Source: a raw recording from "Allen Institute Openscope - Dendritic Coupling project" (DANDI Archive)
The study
Two depths of mouse visual cortex are imaged at once to ask whether coupling between apical dendrites and cell bodies of pyramidal neurons depends on how well visual input matches predictions.

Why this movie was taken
It is one excerpt of many recordings, not chosen for its content. An awake head-fixed female mouse (Rbp4-Cre;Camk2a-tTA;Ai93, 162 days), free to run on a wheel, views familiar movies played forward. Layer 5 pyramidal neurons in the lateromedial visual area express GCaMP6f (brighter when calcium rises). Left: nominal depth 60 µm, aimed at apical dendrites. Right: 306 µm, aimed at cell bodies. Bright cells can ghost at the same spot in the other panel. Movies: 'worms' 0.8-9.8 s, 'flower' 10.8-19.8 and 20.8-29.8 s, 'Touch of Evil' 30.8-39.6 s, with 1 s blanks between. Running, in 2 s means: about 6-12 s (peak 27 cm/s) and 22-28 s (peak 72 cm/s), otherwise near zero. The clip has 135 frames over 39.56 s, about 0.3 s apart; each averages two raw frames, then a 3-frame running mean blurs fast changes. Motion-corrected by the authors, not denoised; smoothing is heavier on the right. Contrast is fixed but separate per panel. Scale not recorded; the picture may be rotated or mirrored.

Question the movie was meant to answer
Does fluorescence change in either plane, where and when, and is there any relation between the planes, the movies or running?

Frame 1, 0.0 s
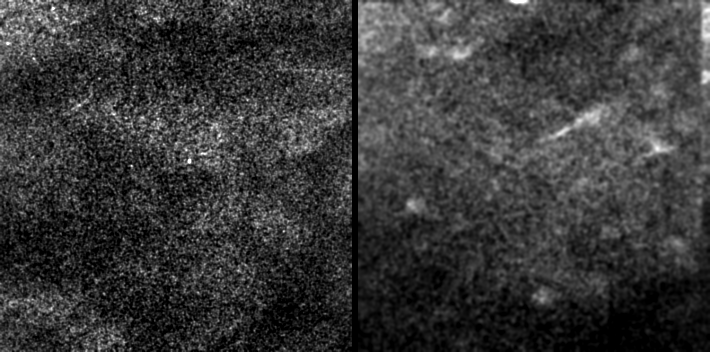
Layer 5 pyramidal neurons span most of the cortical depth: the soma and basal dendrites collect feedforward and local input, while an apical trunk climbs to a tuft near the pia, where feedback from higher areas arrives. From other work, sodium spikes can backpropagate up the trunk, and strong tuft input can trigger dendritic calcium spikes that drive bursts at the soma. Both let calcium in through voltage-gated channels, so GCaMP6f reports spiking in the soma and mixed local and backpropagated events in the dendrites. The experiment asks how tightly these two compartments rise together when the visual input is familiar and predictable.

At this moment the mouse is still and "worms" has not begun. This is probably one of the 1 s blanks within a longer session, so activity now may be spontaneous or the tail of a response to an earlier movie. In the superficial plane the tuft neuropil gives only a weak, patchy haze with a few short segments and specks, and no branch clearly stands out. In the deeper plane one slanted process widens toward one end, probably an apical trunk or oblique dendrite crossing the plane, and a few compact spots may be small somata or trunks in cross-section. No ring-shaped cell body is clear yet; 306 µm may lie above many layer 5 somata, although a related dataset recorded them at 375 µm under a window that compresses the brain (PMC10192216). One frame cannot separate raised calcium from high indicator expression.

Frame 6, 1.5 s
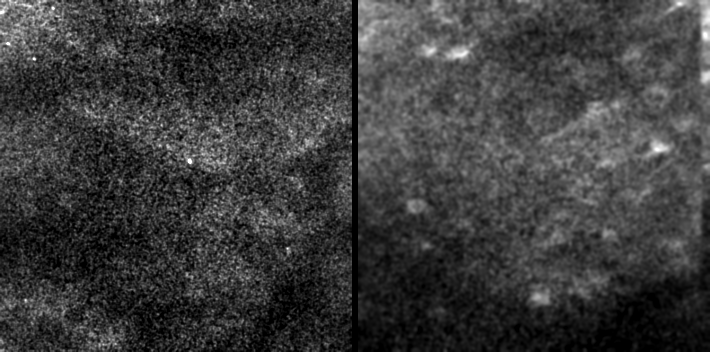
The slanted process in the deeper plane is probably clearing calcium after activity that began before the clip. It dims steadily from the start, to about half its initial excess by 0.9 s and close to baseline by 1.5 s, and leaves a faint outline. That fits GCaMP6f decay, stretched by the running mean, as pumps and exchangers remove calcium. The fall begins before "worms" starts at 0.8 s, so the movie did not trigger it, which strengthens the case for raised calcium rather than expression alone at 0.0 s.

Neighbouring structures do not follow it. The compact bright structure farther along stays bright and looks fuller. A structure at one corner and a small spot below the slanted process rise weakly from about 0.9 to 1.5 s, just after movie onset, while the slanted process keeps falling. Such independence suggests separate cells or branches; these two weak rises could be an onset response, but a slight focus shift could also swap what is in the plane, since a bright spot at one edge disappears.

The tuft plane shows no matching event: a few faint segments fade, while one speck stays bright. With the mouse still, there is at most a small response to movie onset and no sign of coupling yet.

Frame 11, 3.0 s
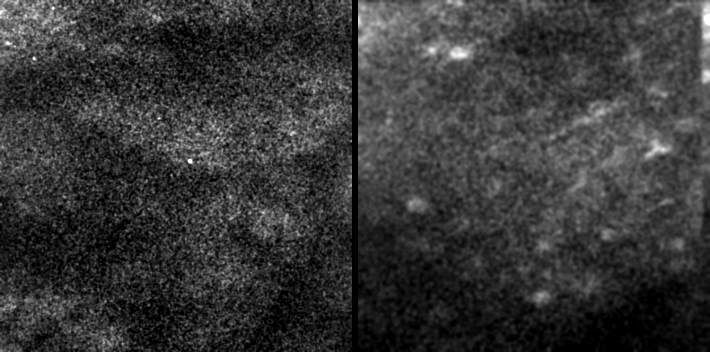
One cell body or trunk cross-section near the dark margin of the deeper plane probably has a brief calcium rise during "worms". It brightens from 1.5 s to a peak near 2.1 s, then dims by 3.0 s. A few spikes letting calcium in, followed by extrusion, would give this time course, although the running mean stretches it. By 3.0 s a second structure, one member of the bright pair, has just brightened while its partner has not, which again points to separate cells or branches.

A further change looks more like the tissue moving slightly in depth. Between about 2.4 and 2.7 s, the compact bright structure becomes forked, like a dendritic branch point, and thin oblique neurites come into view nearby. The slanted process also resolves into a finer, longer line. Calcium alone would brighten these neurites without reshaping the fork, so a change of focus may have added to the earlier dimming of the slanted process.

The tuft plane keeps its diffuse haze, with at most a slightly clearer rounded patch. No tuft event accompanies the deeper rises, so coupling remains unshown.

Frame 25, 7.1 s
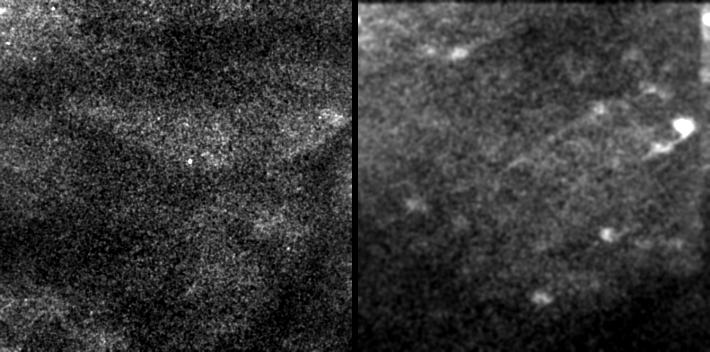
Individual deep-plane neurons and short tuft branches are probably having separate calcium events during "worms", rather than one population response. One member of the bright pair stays raised to about 4.1 s, then declines through 5.6 s. Around 4.4-5.3 s, while the mouse is still, a spot near one corner and then a swelling with a thin neurite brighten in the deeper plane, and they are mostly gone by 5.9 s; faint tuft patches at nearly the same places are probably their ghosts. At 5.0-5.6 s a short tuft segment beside the persistent speck, and a smaller one farther away, light up together and are gone by 6.5 s. Neither has a deep match, so they are probably real dendritic events, perhaps branches of one tuft. The overlap in time with the deep events is suggestive, but nothing shows that they belong to the same cell.

The strongest rise follows running onset near 6 s: a probable soma or thick trunk appears next to the fork by 6.5 s and is intense by 7.1 s, joined to it by a thin process, so the fork may be its dendrite. A separate spot also brightens. Arousal could be raising their firing, although running can also shift the focal depth. The tuft patch at nearly the same position at 7.1 s follows the deep cell as a ghost would, so it is weak evidence for coupling.

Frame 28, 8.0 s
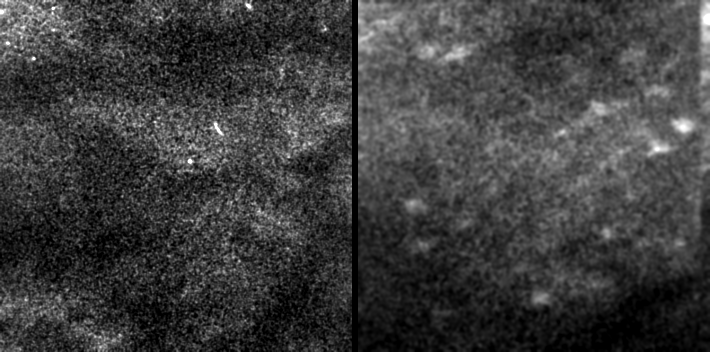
The soma or trunk beside the fork is probably clearing calcium while the mouse keeps running. It holds near its peak through 7.7 s and has clearly begun to fall by 8.0 s. The separate spot below it fades earlier, and neither structure shows a sustained rise with running. Some of this loss may be tissue displacement: the thin link to the fork and the long oblique neurites vanish together, while the fork itself stays bright.

A short tuft branch instead lights up by 7.4 s and stays bright to 8.0 s. Three smaller tuft sites spread far from it join from 7.7 s and peak together at 8.0 s. The branch's sharp, thin shape is not seen in the deeper plane, where only a fainter spot appears on the slanted process at about the same place at 8.0 s, and the smaller sites have no deep match. These are therefore probably real dendritic calcium events, unless movement brought the branches into focus. In other V1 recordings, tuft branches of one layer 5 cell rise almost in unison (PMC6974354), so the three synchronous sites may belong to one tuft.

The tuft events follow the deep rise, but no visible trunk links the planes. The earlier tuft patch fades with the deep cell, strengthening the ghosting explanation.

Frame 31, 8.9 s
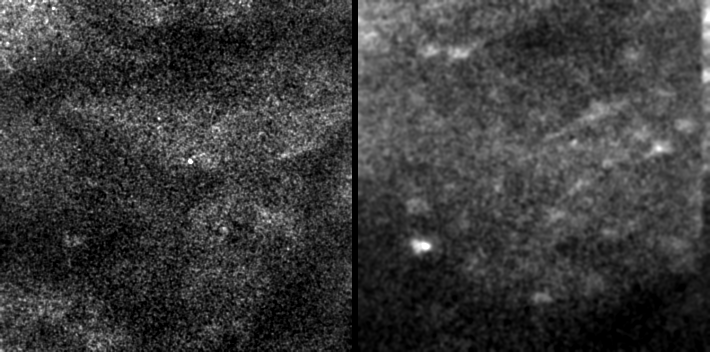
A deep-plane neuron near the dark margin is probably firing a burst late in "worms", while the mouse runs. Its compact soma or trunk cross-section is barely visible at 8.0 s, then brightens at every step to its highest level at 8.9 s. The running mean would stretch even an abrupt spike-driven calcium rise into such a ramp, so the number of spikes cannot be judged. A faint neighbour just above it does not join in, which argues for cell-specific firing rather than a general rise with running.

The short tuft branch does the opposite: its calcium fades by 8.3 s and is almost gone by 8.6 s, as does the distant spot. A weak tuft patch appears by 8.6 s close to the bright deep cell's position, so ghosting is the likelier explanation than coupling.

The oblique deep neurites return by 8.6 s while a thin line sharpens in the tuft plane, suggesting a small depth shift, which could also have helped remove the tuft branch.

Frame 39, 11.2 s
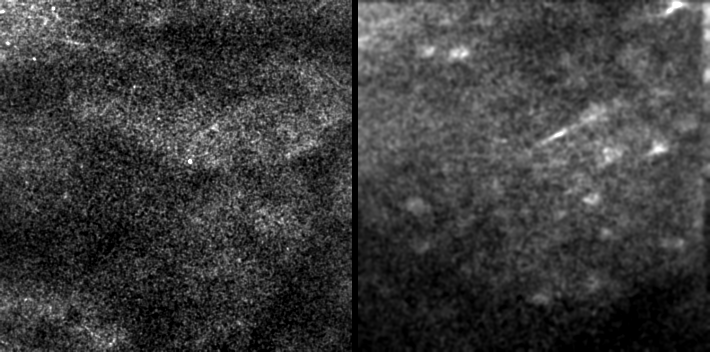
The deep neuron near the dark margin has probably stopped bursting and is clearing calcium. It holds near its peak to about 9.2 s, then dims steadily through 10.3 s and is almost gone by 10.9 s, while its faint neighbour stays visible, so extrusion explains this better than movement. A spot below the slanted process and another farther away rise briefly around 9.2-10.3 s, out of step with each other, which again suggests cell-specific events.

Soon after "flower" begins at 10.8 s, a group rises together: the slanted process brightens sharply by 11.2 s, along with a structure at one corner, a probable soma or trunk beside the fork and a separate spot below it. In the tuft plane, thin branches near two corners appear by 11.2 s. This could be a shared response, but the fork turns compact and its oblique neurites vanish by 10.9 s, returning toward their appearance early in the clip, so a depth shift may contribute. One corner branch lies over the bright deep corner structure, and a short segment lies over the slanted process; both may be ghosts. The long thin branch near the other corner has no deep match and is probably a real tuft event. Its rise with the deep group could mean coupling or a shared response to the movie's opening; one onset cannot tell.

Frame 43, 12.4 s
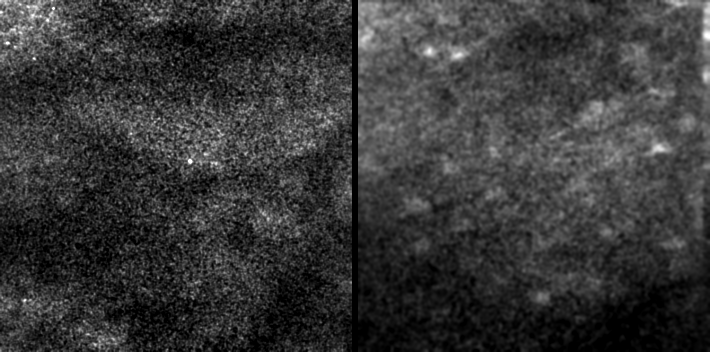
The deep neurons and processes that lit up at "flower" onset have finished a brief shared episode, although the movie continues. The slanted process, the corner structure and the spots beside and below it stay bright through about 11.8 s, then drop sharply by 12.1 s and are nearly gone by 12.4 s. Ended spiking followed by calcium extrusion could do this, but so many structures falling in one step, just as running stops near 12 s, also fits the tissue settling to another depth. The thin slanted line fades more than its broad end, a thin neurite appears beside the bright pair, and the compact structure farther along stays bright, so the loss is selective.

In the tuft plane, the corner branch lying over the deep corner structure holds to 11.8 s and drops with it at 12.1 s, and the segment overlying the slanted process disappears too, supporting ghosting for both. The long thin branch near the other corner, which has no deep match, starts to fade one step earlier, at 11.8 s, and is nearly gone by 12.1 s. This tuft branch and the deep group therefore share one brief episode to within a few tenths of a second. Onset, running and movement remain inseparable here, and no trunk joins them.

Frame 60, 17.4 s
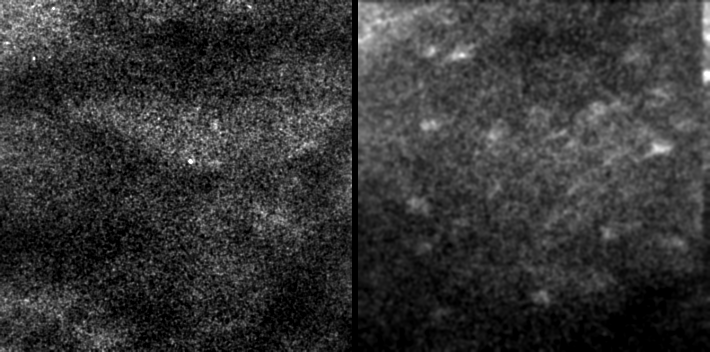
Deep-plane neurons have returned to sparse, staggered firing while "flower" continues and the mouse sits still. A probable soma or trunk cross-section between the bright pair and the dark margin brightens strongly by 13.3 s, peaks near 13.6 s, is still raised at 14.2 s and is gone by about 16 s. A rapid calcium rise followed by slower extrusion fits a short burst. The bright pair and the patch beside this cell persist throughout, so movement is a poor explanation.

A separate spot and a thin neurite light up together around 14.2 s and are lost by 14.8-15.1 s, perhaps parts of one cell. Another compact cell, nearest the bright pair, rises from 16.2 s to a peak at 17.1 s and is starting to fall at 17.4 s, when a neighbour brightens faintly. These events need neither running nor movie onset, though particular scenes could drive them.

In the tuft plane, a short oblique segment is clearest around 14.2-14.8 s and again at 17.4 s. It overlies the deep fork, so ghosting may explain it. The tuft sites that lit together at 8.0 s show a faint shared rise at 14.2-14.8 s, only just above noise. A faint tuft patch at 17.4 s lacks a clear deep match, leaving coupling unshown.

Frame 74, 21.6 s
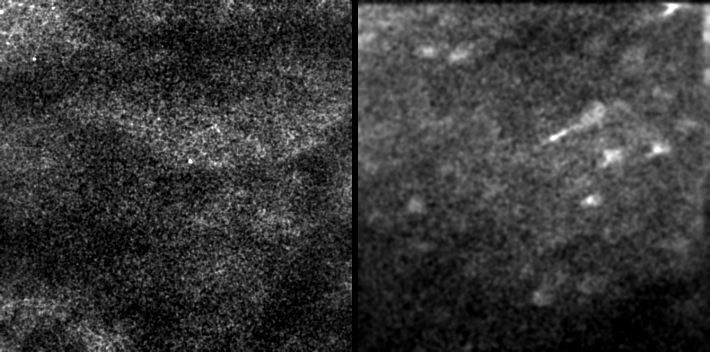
Several deep-plane neurons and processes probably respond to the second "flower" onset at 20.8 s. The slanted process, only faint at 20.1 s, brightens at 21.0 s and strengthens by 21.6 s. A probable soma or trunk beside the fork, a spot below it and the corner structure rise with it. The same four structures lit up at the first "flower" onset with almost the same delay, and this time the mouse is still near rest, which weakens running as the common cause. Movement just before the run at about 22 s remains possible: the oblique neurites running to the fork, clear at 20.1 s, are lost by 21.6 s.

Before the onset, firing stays sparse. The compact cell nearest the bright pair, which peaked at 17.1 s, fires again to a stronger peak at 19.5 s. A deep patch, a small spot and the cell near the dark margin are also raised around 18.9-19.5 s; all fade by 20.1-21.0 s, around the movie's end.

In the tuft plane, the same two corner branches sharpen as at the first onset. One again lies over the deep corner structure and climbs with it to 21.6 s, as a ghost would. The long thin branch without a deep match is clear at 21.0-21.3 s and weaker by 21.6 s, while the deep cells still rise. Its return is the best evidence yet that some tuft and deep structures are active together, but a shared response to the movie's opening would look the same.

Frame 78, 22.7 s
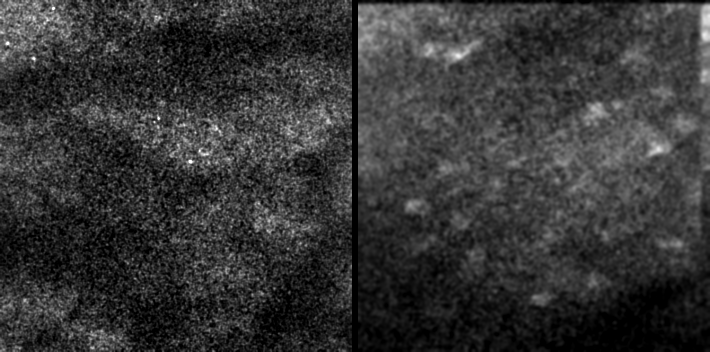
The deep neurons and processes that lit up after the second "flower" onset end their shared episode as the mouse starts to run. The slanted process, the soma or trunk beside the fork, the spot below it and the corner structure dim together at 21.8 s and are nearly lost by 22.1-22.4 s. The group also faded about 1.3 s after the first "flower" onset, then as running stopped, so a transient response tied to the movie's opening, followed by calcium extrusion, becomes more plausible than control by running.

A depth shift probably adds to the loss. A thin neurite emerges beside the bright pair by 22.1 s, as it did at 12.4 s, and a short process comes into view elsewhere, while the fork and the slanted process's broad end persist.

In the tuft plane, a short curved segment appears beside the persistent speck by 22.4-22.7 s, without a clear deep match. It could be a local dendritic calcium event or a branch moving into focus; it follows the deep decline, so coupling remains unshown.

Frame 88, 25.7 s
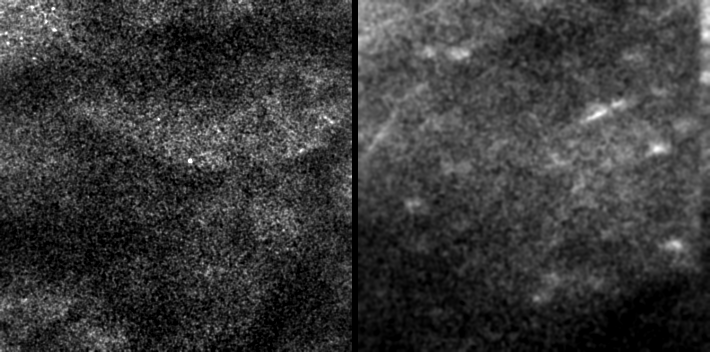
Deep-plane neurons fire in sequence while the mouse runs fast through "flower", and part of the sequence repeats the first showing. The probable soma or trunk between the bright pair and the dark margin brightens by 23.3 s, peaks around 23.6-24.5 s and is well down by 25.7 s. This cell also fired at 13.6 s, so it has been active about 3 s into both showings, once at rest and once running. Scene content is therefore a likelier driver than running. A spot close by barely changes, which argues against movement. Near the dark margin, another cell rises to 25.1 s, then fades.

The slanted process brightens from 24.2 s and is a sharp line by 25.7 s, when a spot below it is also bright. The bright stretch is now toward its broad end; the thin stretch that lit at both "flower" onsets stays dark. This may be another part of one tilted dendrite or a different dendrite. A depth shift may contribute: the fork turns compact, its oblique neurites fade and a long thin neurite emerges elsewhere.

In the tuft plane, a short branch is bright at 24.2-25.1 s together with at least two small sites, all without a deep match. The same sites lit together at 8.0 s, so they are probably branches of one tuft or a small set of co-active cells, unless running moved them into focus both times. They overlap several deep rises, but nothing links them to one deep cell. A tuft speck at 25.4-25.7 s lies away from the fork and has no clear deep match.

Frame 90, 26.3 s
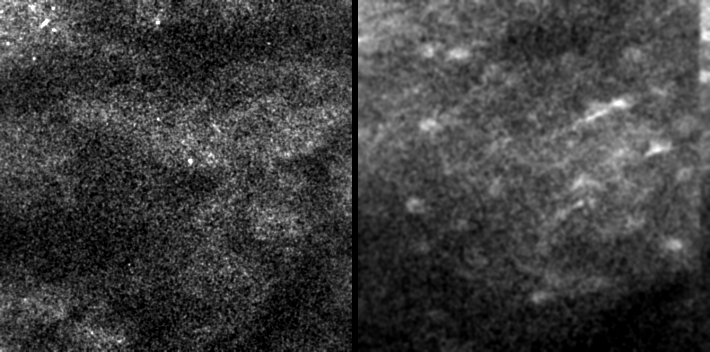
Several deep-plane processes stand out together while the mouse runs fast, from raised calcium, a depth shift or both. The fork regains its elongated shape, the long thin neurite seen at 25.7 s is lost by 26.3 s, and a chevron-shaped process with a thin neurite below it emerges over the same two steps, so new outlines here are weak evidence of firing. The slanted process reaches its brightest for this episode at 26.3 s, and its strongest signal moves toward one end, as expected if a different stretch of a tilted dendrite enters focus or a second dendrite becomes active. The compact cell nearest the bright pair, which fired at 17.1 and 19.5 s, brightens again by 26.3 s; returning at the same spot, it is better explained by calcium than by a new structure coming into view. The bright pair persists.

In the tuft plane, the speck seen at 25.7 s fades by 26.3 s. A different short segment and a separate speck brighten at 26.3 s without deep matches. They could be local or backpropagated dendritic calcium events or branches moved into focus; coupling remains unshown.

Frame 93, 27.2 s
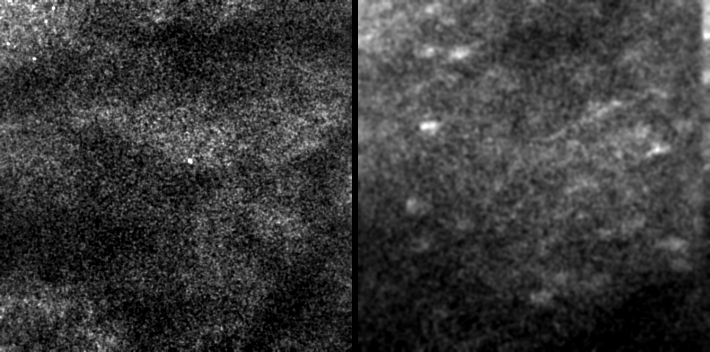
The deep dendrites that stood out at 26.3 s are probably clearing calcium while the mouse is still running, although tissue movement may share in the loss. The slanted process dims gradually, by about a third by 26.6 s and about half by 27.2 s, and keeps a faint outline, with its far end now tracing a thin, curved extension. Calcium extrusion could explain the dimming, but not the newly visible stretch, which suggests a different focal depth. The chevron and the neurite below it also fade gradually and are nearly lost by 27.2 s, while the fork and bright pair persist.

The compact cell nearest the bright pair does the opposite: it brightens by 26.6 s and holds its peak at 26.9-27.2 s, about 6.3 s into the movie. In the first showing it peaked at the same point, at 17.1 s, with the mouse still. A scene-locked burst in one cell or trunk is therefore more likely than running or movement.

In the tuft plane, the short corner segment and separate speck hold to 26.9 s, then fade together by 27.2 s. Moving in step, they may be branches of one tuft. They do not track the slanted process's gradual dimming or the compact cell, and their shared loss may be movement, so coupling remains unshown.

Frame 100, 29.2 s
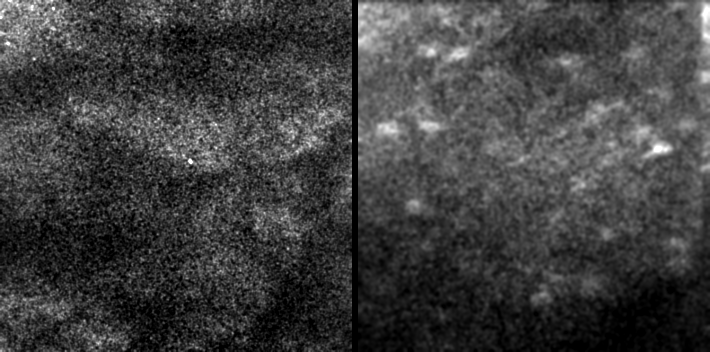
Deep-plane neurons are again firing at staggered times as the run ends near 28 s and "flower" plays out. The compact cell that was bright at 27.2 s dims through 28.3 s, consistent with calcium clearance, then rises again to 29.2 s. In the first showing this cell also fired a second time late in the movie, at 19.5 s, so its pair of events repeats in order and nearly in timing. A patch above the slanted process, raised at 19.5 s, is raised again at 28.9-29.2 s. Beside the compact cell, a probable soma with a slightly dark centre emerges at 28.9 s and is bright by 29.2 s. Its neighbours barely change over that step, so a new burst is more likely than movement, and it begins after running has stopped.

The thin neurite beside the bright pair, with a small swelling, is clearest at 27.8 s and lost by 28.6 s. It could be a brief dendritic calcium rise, but the slanted process's curved extension disappears over the same period, so tissue settling may contribute. The fork becomes more compact and brighter by 29.2 s.

The tuft plane shows only very faint short segments around 27.8-28.6 s, one overlying the thin deep neurite as a ghost would, and both are gone before the new deep rise. Coupling remains unshown.

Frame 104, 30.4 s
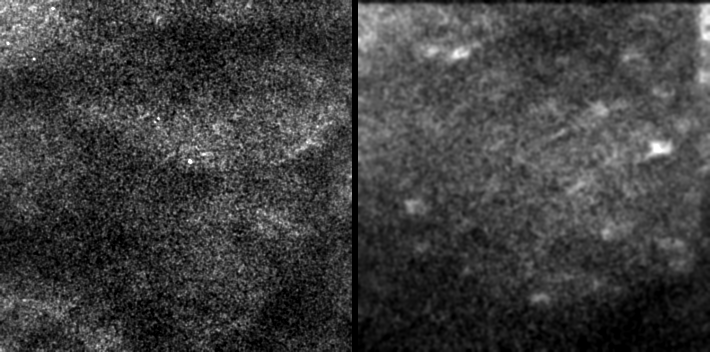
Two neighbouring deep-plane somata or trunk cross-sections have probably stopped firing and are clearing calcium as "flower" gives way to the blank at 29.8 s. The one nearer the slanted process dims first, by 29.5 s; the other holds until then, falls by 29.8 s and is nearly gone by 30.1 s. The staggered decline suggests separate bursts, and because both losses began by the movie's end, the blank is unlikely to have caused them.

The fork instead becomes fuller and brighter by 29.8 s and stays so to 30.4 s. Raised calcium is possible, but a thin stretch of the slanted process also sharpens at 29.5 s and is lost by 30.4 s, so a small depth shift may contribute even with the mouse still. The bright pair persists.

In the tuft plane, a longer oblique segment sharpens by 30.1-30.4 s. It overlies the fork but extends beyond it, so ghosting may explain only part. A tiny segment beside the persistent speck, visible from 29.8 s, has no clear deep match. Coupling remains unshown.

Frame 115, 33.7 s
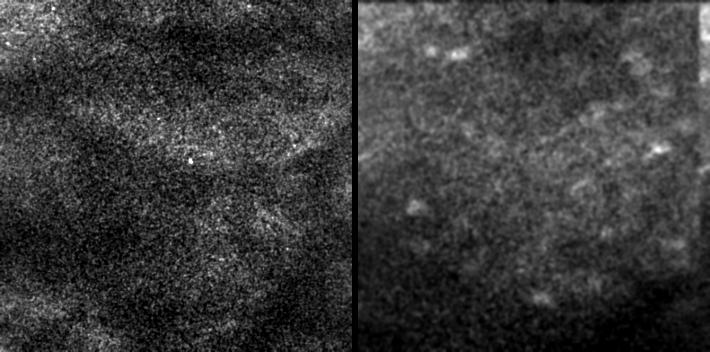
One deep-plane soma or trunk cross-section below the fork probably fires a brief burst around the onset of "Touch of Evil" at 30.8 s. It is already rising at 30.4-30.7 s, peaks at 31.0 s, falls by 31.6 s and is gone by 31.9 s, as expected for GCaMP6f calcium clearance. Even allowing for the running mean, the rise probably starts in the blank, so the movie may not have caused it. The slanted process and its partners, which brightened at both "flower" onsets, stay near baseline, so that shared response depends on the movie's content rather than on onset alone.

The fork dims and narrows gradually through 33.7 s, too slowly for one calcium decay; falling activity or slow focal drift could explain it. The slanted process's thin stretch only flickers weakly, with the mouse still.

In the tuft plane, a tiny segment stands out at 31.0 s and is gone by 31.6 s. It lies where the short branch lit up at 7.4-8.0 s, close to the slanted process, so it may be that branch active again, though much more weakly. It overlaps the deep burst in time but lies elsewhere. Coupling remains unshown.

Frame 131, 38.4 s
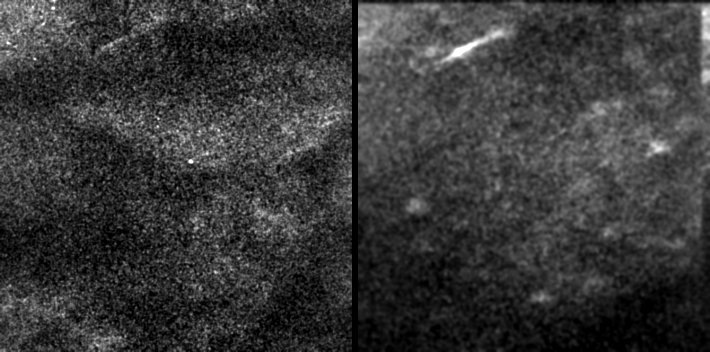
A slanted deep dendrite or trunk running through one member of the bright pair probably has a strong calcium rise deep into "Touch of Evil", with the mouse still. Only its compact part is normally visible; from 37.8 s the thin stretch beside it lights up too, and the whole process is bright by 38.1-38.4 s. It is a different structure from the process that answered both "flower" onsets, which stays dark. A backpropagated burst or local dendritic spike could cause this. The fork alters shape slightly, so a small depth shift may contribute, but the pair's other member and the soma-like spots elsewhere barely change, which favours calcium. The same pair member also rose at about 3-5 s in "worms".

Other deep events are separate. A ring-shaped cell, probably a soma with a dark nucleus, is bright at 33.7-34.5 s and again near 35.4 s. A structure at the edge peaks at 34.5 s and is mostly gone by 35.1 s. A probable soma or thick trunk on the broad end of the slanted "flower" process is bright at 36.0-36.6 s and fades through 38.4 s, as expected for a short burst and calcium clearance, without its thin stretch joining in.

In the tuft plane, a line appears with the bright deep process at nearly the same position and angle, so ghosting is likelier than coupling. A separate small tuft site peaks at 37.8 s, just before the deep process, without a deep match.

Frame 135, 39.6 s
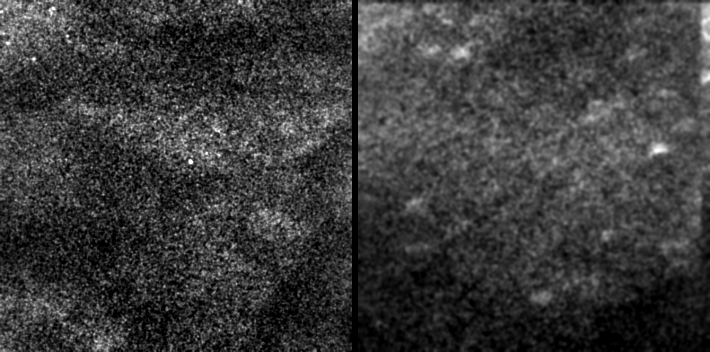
The deep dendrite or trunk through the bright pair is probably clearing calcium after its brief event, before "Touch of Evil" ends at 39.6 s and with the mouse still. It dims at each step from 38.4 s; the thin stretch lingers to 39.0 s and is nearly lost by 39.3 s, leaving the pair as before. Thin dendrites usually clear calcium faster because they have more membrane per volume, and the thicker part also holds more indicator. A depth shift may contribute, since the fork becomes compact and brighter by 39.6 s.

In the tuft plane, the matching line is faint at 38.7 s and gone by 39.0 s, which fits ghosting.

Across the clip, deep activity is mostly sparse and staggered, but much of it repeats between the two showings of "flower": the group at the opening, the cell about 3 s in, and the compact cell that fires twice late in the movie. Activity is somewhat higher in the two runs, yet these repeats occur at rest and while running. A few tuft branches light up without a deep match, one of them at both "flower" onsets with the deep group; direct coupling within a cell remains unshown.

